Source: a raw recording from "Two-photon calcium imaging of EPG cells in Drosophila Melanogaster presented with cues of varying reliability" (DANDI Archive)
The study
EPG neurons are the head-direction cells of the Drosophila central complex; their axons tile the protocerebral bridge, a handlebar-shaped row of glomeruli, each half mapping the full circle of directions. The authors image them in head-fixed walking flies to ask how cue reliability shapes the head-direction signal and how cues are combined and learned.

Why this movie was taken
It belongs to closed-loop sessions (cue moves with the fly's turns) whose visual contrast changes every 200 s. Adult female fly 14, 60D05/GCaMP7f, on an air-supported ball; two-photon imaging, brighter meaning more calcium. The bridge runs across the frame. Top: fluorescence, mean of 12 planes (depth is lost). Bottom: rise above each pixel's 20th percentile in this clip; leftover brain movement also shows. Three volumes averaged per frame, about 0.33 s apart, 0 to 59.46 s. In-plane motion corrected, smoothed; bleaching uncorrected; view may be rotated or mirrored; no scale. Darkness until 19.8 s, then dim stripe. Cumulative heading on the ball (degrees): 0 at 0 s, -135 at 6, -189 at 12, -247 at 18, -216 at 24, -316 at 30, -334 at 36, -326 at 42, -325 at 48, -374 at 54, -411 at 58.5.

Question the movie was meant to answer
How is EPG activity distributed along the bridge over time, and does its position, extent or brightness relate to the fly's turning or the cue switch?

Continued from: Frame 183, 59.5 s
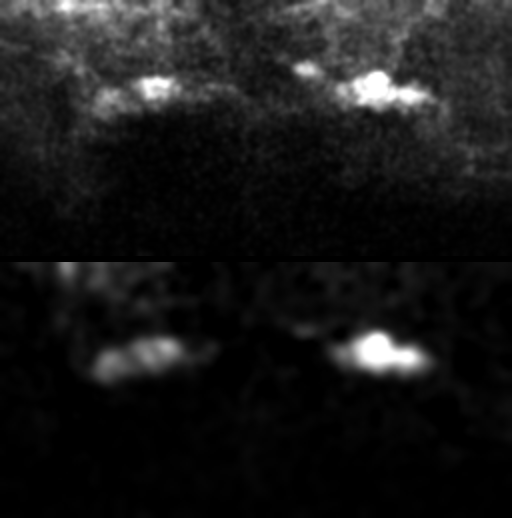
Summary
EPG neurons hold the fly's heading as one activity bump in a ring, which the bridge repeats in each half. In other work, recurrent excitation and broad inhibition sustain the bump, PEN neurons rotate it during turns, and visual ring neurons anchor it. In darkness, both copies persisted and moved the same way across the bridge, following the fly at first but overshooting by 7.2 s and stepping against its turn at 14.7 s. Stripe onset at 19.8 s forced no visible jump. Both copies brightened strongly by 22.2 s, then dimmed and advanced by 23.8 s. They wrapped around the map at 28 to 30 s as the fly turned 120°, and rocked with its small turns until 37.9 s. From 39 to 47 s the bump weakened, swung backward and returned as the fly turned out and back. It advanced strongly at 50.0 s, swung back by 55.2 s, and recovered by 56.8 s, again with the fly. At 59.5 s it remained lit, with unequal copies.

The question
The movie largely answers for position. EPG activity forms two matched patches that move together, with both ends of a half active during wrap-around (0.0 and 28.1 s). Turns toward more negative heading push the bump one way and reverse turns push it back (30.1, 37.9, 42.5 and 56.8 s). With heading sampled every 1.5 s, bump steps correlate with turns at about 0.8 after stripe onset, with a gain near one and a lag of about 0.3 to 0.6 s, but only about 0.5 before. In darkness the bump's offset from heading drifted by roughly 170°, about half a turn; under the stripe it still wandered by tens of degrees. That fits visual anchoring, but two other flies given the same switch did not track better afterward, so one switch cannot establish a cue effect. Extent varies from broad (0.0, 22.2 s) to compact (36.9, 50.0 s). Mean brightness before and after the switch is nearly equal, it falls before onset, and it shows no relation to the size of the sampled turns. Walking speed, which raises the EPG bump in other work (PMC5440168), is not given.

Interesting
First, the two copies differ in brightness, and the balance often changes within about 0.3 s (32.3, 37.2 and 59.1 s). Most such jumps are in one half, grow toward its lateral tip, include silent glomeruli and leave the other half unchanged. A tilt moving that arm in and out of the imaged depth is the likeliest cause; side-specific inhibition is a weaker rival. Co-expressing a calcium-insensitive red marker and examining single planes would test it.

Second, the bump stepped nearly two glomeruli between 13.4 and 14.7 s while the fly turned about 35° the opposite way in darkness. Drift of an unanchored ring is plausible, since errors accumulate in darkness in other work (PMC5440168), but a fast turn between samples could be missed. I am fairly sure of the movement, less of its cause. Full-rate heading across many dark periods would separate these.

Third, bright structures above the bridge, at the edge of the view, brighten when the bump occupies particular glomeruli (27.1, 36.9 and 46.4 s), with similar preferred positions in both halves of the movie, and fine processes run from there toward active glomeruli. They may be EPG cell bodies and neurites carrying the same heading-tuned calcium. The spot just above the bridge near the midline does not follow the bump. Confidence is moderate; sparse labelling with plane-by-plane imaging would test it.

